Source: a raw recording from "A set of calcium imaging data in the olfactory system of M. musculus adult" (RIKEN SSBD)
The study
The dataset holds in vivo two-photon GCaMP imaging at several levels of the adult mouse olfactory system, from sensory neurons to mitral/tufted cells. It compares activity during nasal airflow (natural breathing, artificial sniffing or continuous flow) and during odors at several dilutions.

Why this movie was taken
It is one trial of a concentration series that includes octylamine, 'Pna' (probably phenethylamine) and blank trials. Here the odor is 'Pna' 1:900, read from the file label. The mouse is tracheotomized, with artificial sniffing at one cycle per 0.6 s (inferred). GCaMP3 reports calcium in mitral/tufted cells, inferred to be dendrites in glomeruli. Both panels show the same 509 x 24 µm strip. Top, gray: fluorescence. Bottom: dF/F against the mean of 48-53 s (black no change, red +30%, yellow +80%, white +150% or more, blue -25%, cyan -50%), blurred by 4 µm. There are 207 frames, 0.106 s apart, each the mean of 3 scans, covering 48.0-69.8 s of a 73 s recording. Stimulus times are not recorded; onset near 55 s is inferred from other trials and unconfirmed here. Motion and bleaching are not corrected, and detector offset is not subtracted.

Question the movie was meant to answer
Does the calcium signal along this strip change during the trial at this odor dilution, and if so where, when and in which direction?

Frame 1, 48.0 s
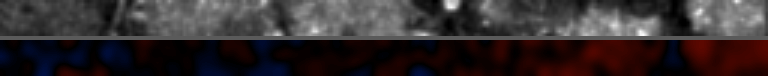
Mitral and tufted cells, the output neurons of the olfactory bulb, each send an apical dendrite into a glomerulus, where it branches into a tuft. There, the axons of sensory neurons sharing one odorant receptor release glutamate onto it. Depolarization and spikes let calcium into the tuft, and GCaMP3 reports that calcium. Periglomerular and short-axon cells inhibit the tufts and the sensory terminals, so an odor can either raise or lower a glomerulus's signal. The strip crosses several patches of finely textured, GCaMP-bright neuropil, probably neighbouring glomeruli, separated by dark gaps that are likely vessels or periglomerular cell layers. The compact bright body in one gap may be a labelled tufted cell soma.

Artificial sniffing should keep drawing air over the epithelium, and airflow alone can drive sensory neurons rhythmically, in part by mechanosensation (PMC7378796). The trial asks which glomeruli a 1:900 dilution of 'Pna', probably an amine, recruits or suppresses.

At this point, before the inferred odor onset, the network is at rest but not uniform. The last two bright patches at one end sit modestly above their own 48-53 s mean, roughly 5-10%, while the opposite half hovers around zero. That could be airflow-driven activity, spontaneous firing, or early bleaching or slow drift; one frame cannot separate them.

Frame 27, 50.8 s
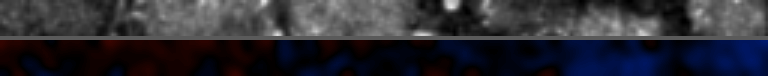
The tufts are in their resting state, and they are following the artificial sniff. The two glomeruli at one end rise to about 5-8% above their mean and fall to about 5-9% below it once every 0.6 s, with crests near 48.6, 49.3, 49.8 and 50.4 s and troughs near 48.4, 49.0, 49.6 and 50.2 s; they are in another trough now. A course this regular rules out bleaching or slow drift as the reason for the raised start, which was simply a sniff crest, and makes irregular spontaneous firing unlikely. Rhythmic glutamate release from airflow-sensitive sensory axons is the likely drive.

Each patch changes as a whole, while the dark gap between these two hardly follows. That fits tufts that share a glomerulus receiving common sensory input and being coupled to one another. The patch at the opposite end has the same rhythm at lower amplitude, about 3-6%, and crests roughly 0.1 s later. No sustained recruitment or suppression is visible, so an odor effect must outlast or exceed these swings.

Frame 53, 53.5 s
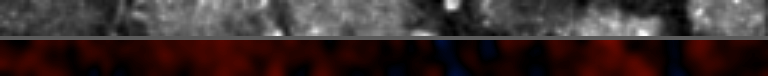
The glomeruli remain in their pre-odor state, and their tufts keep following the airflow rhythm at one calcium pulse per 0.6 s sniff. The two end glomeruli crest about 5-10% above their mean at 51.1, 51.7, 52.2, 52.9 and 53.5 s and sink about 5-9% below it in between. Sniff-driven sensory input explains a pulse this regular better than slower spontaneous activity.

The glomeruli do not crest together. The end glomerus leads, its neighbour follows by about 0.04 s, and the far-half patches crest about 0.1-0.15 s after it with only half the amplitude. Different receptors, or different local inhibition, could set such sniff phases. This fixed order is hard to produce by one shared brain movement, and the putative soma stays in place to well under a micron. The far-half patches are a little higher at this crest than at earlier ones, about 5-7%, but the rise is too small and brief to count as odor recruitment.

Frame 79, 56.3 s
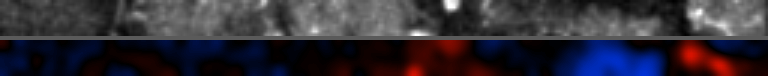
An odor response probably begins here, with opposite signs in neighbouring glomeruli. Within one 0.1 s step at 55.1 s, a thin, winding process in the end glomerulus starts to brighten; it is up about 30% by 55.2-55.3 s and stays raised through 56.3 s, pulsing with the sniff, while the neuropil beside it keeps swinging around its mean. This looks like calcium entering one cell's dendrite, so tufts within a glomerulus need not move together. The putative soma in the gap also steps up at 55.1 s, to about 10-20%, and a second compact body at the strip's edge climbs more gradually to about 20-30%, as expected if they are excited juxtaglomerular or tufted cells.

The glomerulus next to the end one completes its last normal sniff crest near 54.7 s. It falls from 54.9 s, misses the next crest, and sinks to about 15% below its mean by 56.3 s. Inhibition by periglomerular or short-axon cells, or loss of airflow-driven sensory input, could cause this. The far half shows only small fluctuations. Persistent, opposite changes starting within about 0.2 s make brain movement unlikely, and the timing fits the inferred onset near 55 s. The blank trial shows neither the raised process nor the suppression.

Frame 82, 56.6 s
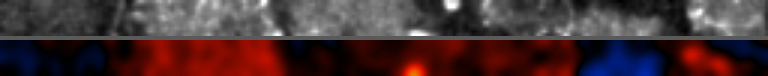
A whole glomerulus in the far half is now being excited, as sensory input probably reaches its tufts more strongly. It sat near its own mean through 56.4 s, then rose to about 8% by 56.5 s and 18% by 56.6 s, beyond its earlier swings. The rise fills the neuropil almost evenly and stops at the dark gap, while the next glomerulus stays near zero. Synchronous glutamate release from one receptor's axons, reinforced by coupling between tufts, would explain this better than brain movement. It lags the first changes by over a second, and it need not be caused by 'Pna': in the blank trial the same glomerulus rises at about 56.2 s, and further, to nearly 40%. A flow change or solvent vapour at valve switching could therefore be the drive. One sniff-locked transient is also possible until it persists.

The compact body at the strip's edge climbs further, to about 50%, strengthening the case for an excited cell. The winding process remains raised and the suppressed glomerulus stays about 10% low. The patch beside that one rises only about 8%, close to its resting range.

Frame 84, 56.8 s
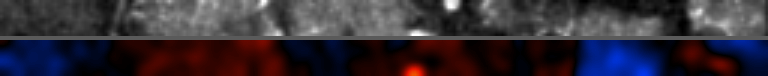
The tufts are losing calcium across most of the strip, as expected if they are entering the falling phase of an artificial sniff. The far-half glomerulus drops from about 18% at 56.6 s to 15% at 56.7 s and 7% by 56.8 s. Its rise and fall fit within one 0.6 s cycle, favouring a sniff-locked transient over a sustained plateau so far.

The winding process declines to about 10% and the edge body to about 35%, while the far-end patch falls about 6% below its mean. The suppressed glomerulus goes from about 9% to 15% below, so its tufts follow the shared fall from an already lowered level. Halving in about 0.1 s is fast for GCaMP3, so slight movement in depth may contribute, although in-plane movement is far under a micron. The differences persist through it: the edge body stays well up and the suppressed glomerulus stays low, which still suggests local excitation and inhibition.

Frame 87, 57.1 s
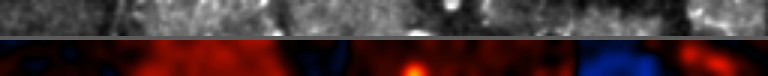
The excited far-half glomerulus is filling with calcium again, as expected if each sniff delivers a fresh pulse of sensory glutamate to its tufts. It fell almost to its own mean by 56.9 s, then climbed evenly to about 9% at 57.0 s and 16% at 57.1 s. This second rise comes about 0.5-0.6 s after the first, matching the 0.6 s cycle, so it supports sniff-locked drive and weakens the idea of a single spontaneous transient.

The winding process in the end glomerulus turns upward sooner, already rising at 56.9 s and reaching about 25-35% at 57.0 s, so its input arrives earlier in the sniff, in the same order as the resting rhythm. The edge cell body has the rhythm too, on a raised level: it peaked near 50% at 56.5 s, dipped to about 35% at 56.7-56.8 s, and is back near 50%. It is probably firing in bursts on each sniff, with calcium that does not clear fully in between. The suppressed glomerulus recovers only to about 10% below its mean, a shared rhythm riding on persistent suppression.

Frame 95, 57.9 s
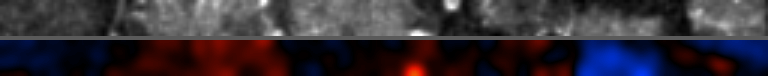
The far-half glomerulus is being driven on each artificial sniff: its tuft calcium crests at 57.2 s (about 20%), falls to about 6% by 57.5 s, and crests again near 16% at 57.7-57.8 s before dropping. With the 56.6 s rise, that makes three crests about 0.6 s apart, strong support for sniff-locked input. Its troughs stay slightly above baseline. Because the blank trial shows the same kind of pulses on a raised floor, stronger at this time, the odor cannot be named as their cause.

The winding process follows the same rhythm earlier, peaking near 57.0 and 57.6 s, consistent with a different sniff phase set by receptor affinity or local inhibition. This lag makes a single shared brain movement less likely as the cause. The edge cell body dips to about 30% at 57.4 s and rebounds to 50% by 57.6 s. The putative soma in the gap has meanwhile lost its early rise and is within a few percent of its mean by 57.2 s, so the two bodies are not one response. The suppressed glomerulus only ripples, staying 11-15% low, consistent with inhibition outlasting single sniffs or with lost airflow drive.

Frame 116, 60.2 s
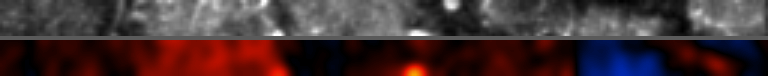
The excited far-half glomerulus receives a pulse of sensory drive with each artificial sniff, and its response is holding steady. Its tufts crest near 58.4, 59.0, 59.6 and 60.2 s, at 15-18% each time, and sink to about 2-6% in between. Feedback inhibition has not shut the tufts down. In the blank trial the pulses start larger and shrink over the same seconds, so the odor may alter their course even if it does not start them. The neighbour across the dark gap stays near zero, as expected if its receptor gets little input here or inhibition cancels it.

The winding process does fade: its crests, which reached about 30-35% near 55.7 s, are now about 10% in one stretch and 20-25% in the other, as expected from sensory adaptation or growing inhibition. It still crests 0.15-0.2 s before the far-half glomerulus, which argues against one shared brain movement. The edge cell body swings between about 33% and 57% without further build-up, suggesting repeated bursts whose calcium clears only partly. The suppressed glomerulus stays about 9-17% below its mean, now for over five seconds, so inhibition or reduced airflow drive is sustained.

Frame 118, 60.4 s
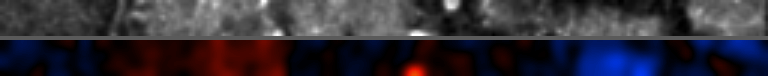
The tufts are shedding calcium between sniff pulses, and this time nearly the whole strip falls within the same 0.2 s. The excited far-half glomerulus drops from about 18% to 13% and then 7%, as expected when sensory glutamate release pauses and calcium is pumped out. Its decay is briefly uneven: the inner two-thirds hold about 9% while the outer part is near 4%. Different tufts may clear calcium or stop firing at slightly different times, or two glomeruli may abut here.

The winding process fades to about 0-5%, and its surrounding neuropil falls about 10% below its mean. The edge cell body drops from roughly 50% to 33%, and the suppressed glomerulus deepens from 10% to 15% below. The process had already passed its crest at 60.0 s and the far-half glomerulus crested at 60.2 s, so they meet on the same falling slope without losing their phase difference. The excited and suppressed sites still keep their opposite signs.

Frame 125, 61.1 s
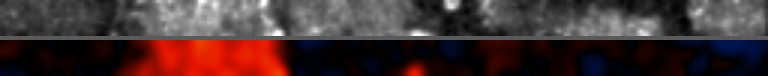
The excited and suppressed glomeruli have just shifted together, probably because the odor ends and inhibition lifts. Until 61.0 s the sniff rhythm continued: the edge cell body peaked near 58% at 60.6 s, the winding process peaked at about 15-20%, and the far-half glomerulus crested later, near 17% at 60.8 s, keeping its phase lag.

Then, within one 0.1 s step, the far-half tufts jump from about 10% to 30%, their highest level so far, while the suppressed glomerulus rises from about 13% below its mean to its mean. The jump comes only 0.2-0.3 s after the last crest, too early for the next 0.6 s pulse of this glomerulus, and about 6 s, or ten sniff cycles, after the first responses at 55.1 s. A timed odor offset fits that interval. Rebound firing after inhibition, or changed sensory drive as the odor leaves, could explain both rises. The winding process and edge cell body do not join, so uniform brightening is unlikely, but a brief movement in depth remains possible until the change persists.

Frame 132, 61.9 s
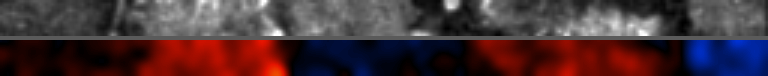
The glomeruli are probably passing through an odor-offset response, with several of them reversing their state. In the excited far-half glomerulus, tuft calcium surges to about 60-65% at 61.3 s, by far its largest rise, then decays to about 20% by 61.9 s. No separate sniff crest interrupts the fall, so this looks like one burst on top of the rhythm. The outermost patch beside it rises only to about 17%, also at 61.3 s. A 'Pna' 1:100 trial shows the same burst, about 53% at 61.5 s, while the blank trial shows only its ordinary sniff pulse. That points to the ending of this odor more than to the valve alone. Cells around other glomeruli are known to fire at odor offset (PMC3578271).

Meanwhile, the edge cell body falls from about 25-30% to near baseline. The formerly suppressed glomerulus dips to about 7% below its mean at 61.5 s, then climbs to 15% above, one sniff after its 61.2 s rise, while the end glomerulus that held the winding process sinks to about 12% below. Loss of odor drive, rebound from inhibition and newly recruited lateral inhibition could together produce this. Sustained opposite changes, with tissue structure little altered, make a brief movement unlikely.

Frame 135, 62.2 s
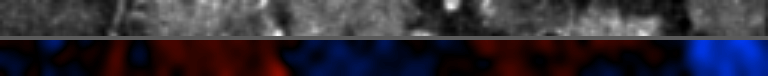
The offset burst is dying away, and the tufts are clearing calcium back toward their pre-odor level. The excited far-half glomerulus holds at about 20% through 62.0 s, then drops to roughly 6% by 62.2 s. The compact bright body at its border stays slightly higher, so it may be a cell firing longer or clearing calcium more slowly. The pause before the drop comes about 0.6-0.7 s after the 61.3 s peak and could be a weak sniff pulse, but it is too small to be sure.

The formerly suppressed glomerulus loses its 15% rise and returns to near its mean. This low comes about 0.7 s after its 61.5 s dip, so it is probably a sniff trough and not the end of the rebound; the lateral position of the neighbouring structures is steady to well under a micron. The end glomerulus instead deepens, from about 12% to 17% below its mean. Its low state is outlasting the burst in the far half, which favours continuing inhibition or lost sensory drive.

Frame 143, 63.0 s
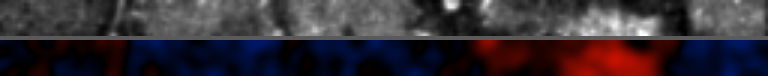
The formerly suppressed glomerulus is now being driven above its pre-odor level, with a pulse on each sniff. Its tufts rise to about 15% by 62.4-62.5 s, return almost to their mean by 62.7 s, then climb to nearly 20% at 63.0 s. With the 61.9 s rise, these high points are roughly 0.6 s apart, and the lows come back to the mean instead of falling below it as they did at rest. Restored airflow drive plus release from inhibition could explain this. The patch beside it, toward the putative soma, follows at about 7-10% on its crests.

The end glomerulus follows a similar rhythm from a lowered level, easing to about 11% below its mean at 62.5 s, sinking to 16% at 62.7 s, then recovering to 5% below. Its inhibition may be lifting, or its sensory input returning. The far-half glomerulus shows only a pulse of a few percent near 62.5 s: its offset burst is over, and its tufts settle slightly below their mean, within the resting range.

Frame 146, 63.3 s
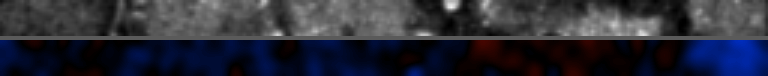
The formerly suppressed glomerulus has finished another sniff-linked pulse, and its tufts are now clearing calcium as sensory drive pauses. Its signal falls stepwise from about 19% above its mean at 63.0 s to roughly 13%, then 6%, and is near zero by 63.3 s. This low comes about 0.6 s after the one at 62.7 s, strengthening the reading of restored airflow-driven input. The patch between it and the putative soma fades more mildly, from about 6% to 2%.

The end glomerulus falls over the same interval, from 5% to 13% below its mean. Its recovery at 63.0 s was therefore partly a sniff crest; but this trough is a little shallower than the 16% one at 62.7 s, so its suppression may also be easing. A shared airflow rhythm explains why these glomeruli fall together. The far-half glomerulus stays slightly below its mean with only a ripple of about 3%, so its offset burst has not restarted.

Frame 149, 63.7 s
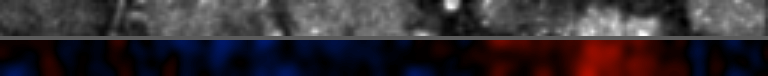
A fresh sniff pulse is now exciting the formerly suppressed glomerulus. Its tufts stay only about 3% above their mean at 63.4-63.5 s, jump to roughly 12% by 63.6 s and hold at 13% at 63.7 s. This is the fourth crest about 0.6 s apart since 61.9 s, which supports restored sniff-driven glutamate release onto tufts freed from inhibition. It is lower than the 19% crest at 63.0 s, so the rebound is probably starting to fade. The patch toward the putative soma rises more weakly, to about 5%.

The end glomerulus recovers in step, from about 13% below its mean to near zero. Its crests have climbed from 11% below at 62.5 s, through 5% below at 63.0 s, to baseline now, and its troughs have become shallower, so its suppression is easing across sniffs. The far-half glomerulus stays about 7% low through 63.6 s and eases to 3% low at 63.7 s. It turns upward about 0.1 s later than the others, the same order as before the odor, which a shared movement would not produce.

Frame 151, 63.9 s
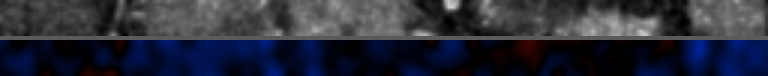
The tufts have come off the latest sniff pulse and are clearing calcium together, as expected when sensory glutamate release pauses between airflow cycles. The formerly suppressed glomerulus falls from about 13% above its mean to roughly 5% at 63.8 s and just under zero at 63.9 s. That is 0.6 s after its 63.3 s low, so the rhythm holds. Its lows still return to about baseline instead of 9-17% below, which fits release from the earlier inhibition.

The end glomerulus drops from near zero to about 8% below its mean, so far shallower than the 13% trough at 63.3 s; it may still be falling, but the series of troughs fits easing suppression. The far-half tufts sit about 5% below their means. A fall this shared fits common airflow drive; movement in depth could still add to it.

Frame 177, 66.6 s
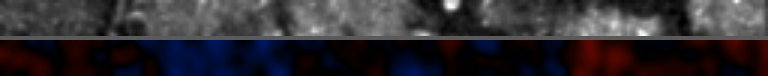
The glomeruli have settled back into airflow-driven activity, with the one that burst at 61.3 s left slightly below its old level. The formerly suppressed glomerulus keeps pulsing every 0.6 s, cresting near 64.3, 64.8, 65.4, 66.0 and 66.6 s. Its crests, about 9% at first, are 5-7% by the end, and its troughs deepen from about 4% to 7% below its mean, the same range as before the odor. Its rebound has therefore faded by about 65 s, as expected if the extra drive or disinhibition was temporary.

The end glomerulus rises and falls with it. It first crests above its mean at 64.2 s, and by 65-66 s it swings from about 5% above to 8-9% below, so its suppression has essentially lifted.

The burst glomerulus still pulses on each sniff, but around a level about 6% low, between 1-3% and 10% below its mean. The blank trial ends with the same glomerulus about 7% low, so this need not be an after-effect of the odor. Slow bleaching, drift in focus or declining airflow input could cause it.

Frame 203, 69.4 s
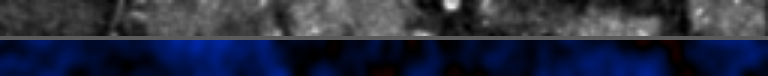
The glomeruli are in their airflow-driven resting state again, and nothing from the odor period is still evolving. The formerly suppressed glomerulus crests about 3-6% above its mean and sinks 6-9% below it on every 0.6 s sniff, the amplitude it had before the odor, and is in a trough now. The end glomerulus swings in step over a similar range, so its suppression has gone.

The burst glomerulus keeps the same rhythm a little later in the sniff, between about 1-2% below its mean at its crests, as at 67.9 and 68.5 s, and 9-10% below at its troughs. Its average stays about 6% low, while its inner neighbour stays within about 3% of its mean. Lasting presynaptic inhibition or adapted input could do this. However, the outermost patch also drifts a few percent down, and the blank trial shows a similar late fall in both, so slow bleaching or focus drift is at least as likely.

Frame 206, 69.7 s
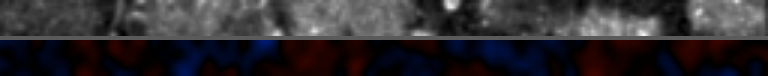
A new sniff pulse is probably driving the tufts, reaching the glomeruli in sequence. The formerly suppressed glomerulus and the end one recover from about 7-9% below their means to near zero by 69.5 s, crest about 5% above at 69.6 s, and begin to fall by 69.7 s. The burst glomerulus is still about 10% low at 69.5 s, then climbs to 2% below its mean by 69.7 s, as its inner neighbour turns slightly positive. This lag of about 0.1 s matches the order seen before the odor and at every stage since, so it is a stable property of these inputs, perhaps receptor sensitivity to airflow or local inhibition. It is hard to explain by one shared brain movement.

The burst glomerulus crests just below its old mean, so a small offset remains under an intact rhythm. The opposite-signed responses and the offset burst have faded, leaving small, airflow-locked fluctuations like those before the odor.

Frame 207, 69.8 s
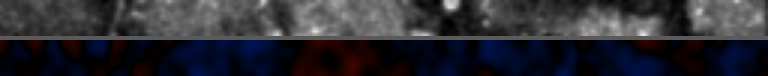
The tufts that crested at 69.6 s are shedding calcium as sensory drive pauses, while the later glomeruli are still at their crest. The formerly suppressed glomerulus slips from about 3% above its mean to 3% below, and the end glomerulus falls similarly.

The inner neighbour of the burst glomerulus stays about 3% up, and the burst glomerulus stays about 2-3% below its mean, compared with 10% below at 69.5 s. Both are late in the sniff, so their input arrives after that of the end glomeruli.

All these changes are within the pre-odor range. Overall, the trial shows local excitation and suppression from about 55 s, a burst and rebound near 61-62 s, and a return to airflow-locked fluctuation. The blank trial lacks the suppression, the raised process, the raised edge body and the burst, so odor is a good explanation for these. It does show the far-half pulses, so odor is not needed for those. Logged stimulus times are still missing.

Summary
In each glomerulus, sensory axons sharing one receptor release glutamate onto mitral/tufted tufts, while local interneurons inhibit both; GCaMP3 reports tuft calcium. From 48 to about 55 s, the glomeruli pulsed once per 0.6 s sniff by 5-10%, the end glomeruli about 0.1 s before the far-half ones. From 54.9-55.1 s, site responses had opposite signs: a winding process rose about 30%, an edge cell body climbed to about 50%, and the glomerulus beside the end one fell 9-17% and stayed low to 61 s. From 56.5 s, a far-half glomerulus pulsed to 15-20% on each sniff. At 61.1-61.3 s it surged to about 62%, then fell to about 6% by 62.2 s. The edge body returned to baseline, and the suppressed glomerulus rebounded, pulsing 13-19% above its mean until about 63.7 s and back in its resting range by 65 s. The end glomerulus sank to 17% below its mean at 62.2 s and recovered by about 65 s. The burst glomerulus ended about 6% low, as it did in the blank.

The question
Yes, the signal changes, in both directions and at particular sites. The far-half glomerulus rises in pulses from 56.5 s and bursts at 61.1-61.9 s; its neighbour across the dark gap stays near zero. The formerly suppressed glomerulus is low from 55 to 61 s and raised from 61.8 to 63.7 s. The edge body is raised from about 55.3 to 61.6 s only. The blank trial has no suppression, no raised process, no raised edge body and no burst, so these are probably odor responses. It does have far-half pulses, even larger (about 39% at 56.3 s), so those cannot be credited to 'Pna'. A 1:100 'Pna' trial repeats the edge body (about 56%), suppression and burst at similar size, so these show little dependence on dilution over this range. Logged stimulus times and repeats are missing.

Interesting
The largest rise comes at 61.1-61.3 s, about 6 s or ten sniffs after the first responses. It recurs with 'Pna' 1:100 (about 53%) but not in the blank, which favours an odor-offset burst, perhaps released from inhibition, over a valve pulse alone. I am sure of the rise and fairly sure it needs odor, unsure of the mechanism. Align it to logged valve times and image sensory terminals.

The far-half glomerulus is also excited in the blank trial. A flow change or solvent vapour at valve switching might drive it; my confidence in either is low. Test with repeated blanks, no-valve controls and varied flow.

The suppressed glomerulus also falls in the octylamine trials (1:100 and 1:300) and rebounds above baseline afterwards, so its suppression is not specific to 'Pna'. The edge body responds strongly only to 'Pna' (about 12% or less with octylamine), so it looks odor-selective. A sideways shift is unlikely: stable structures drift by 0.2-0.3 µm at most. Depth movement is untested. Local GABA receptor block and sparse labelling would test both.

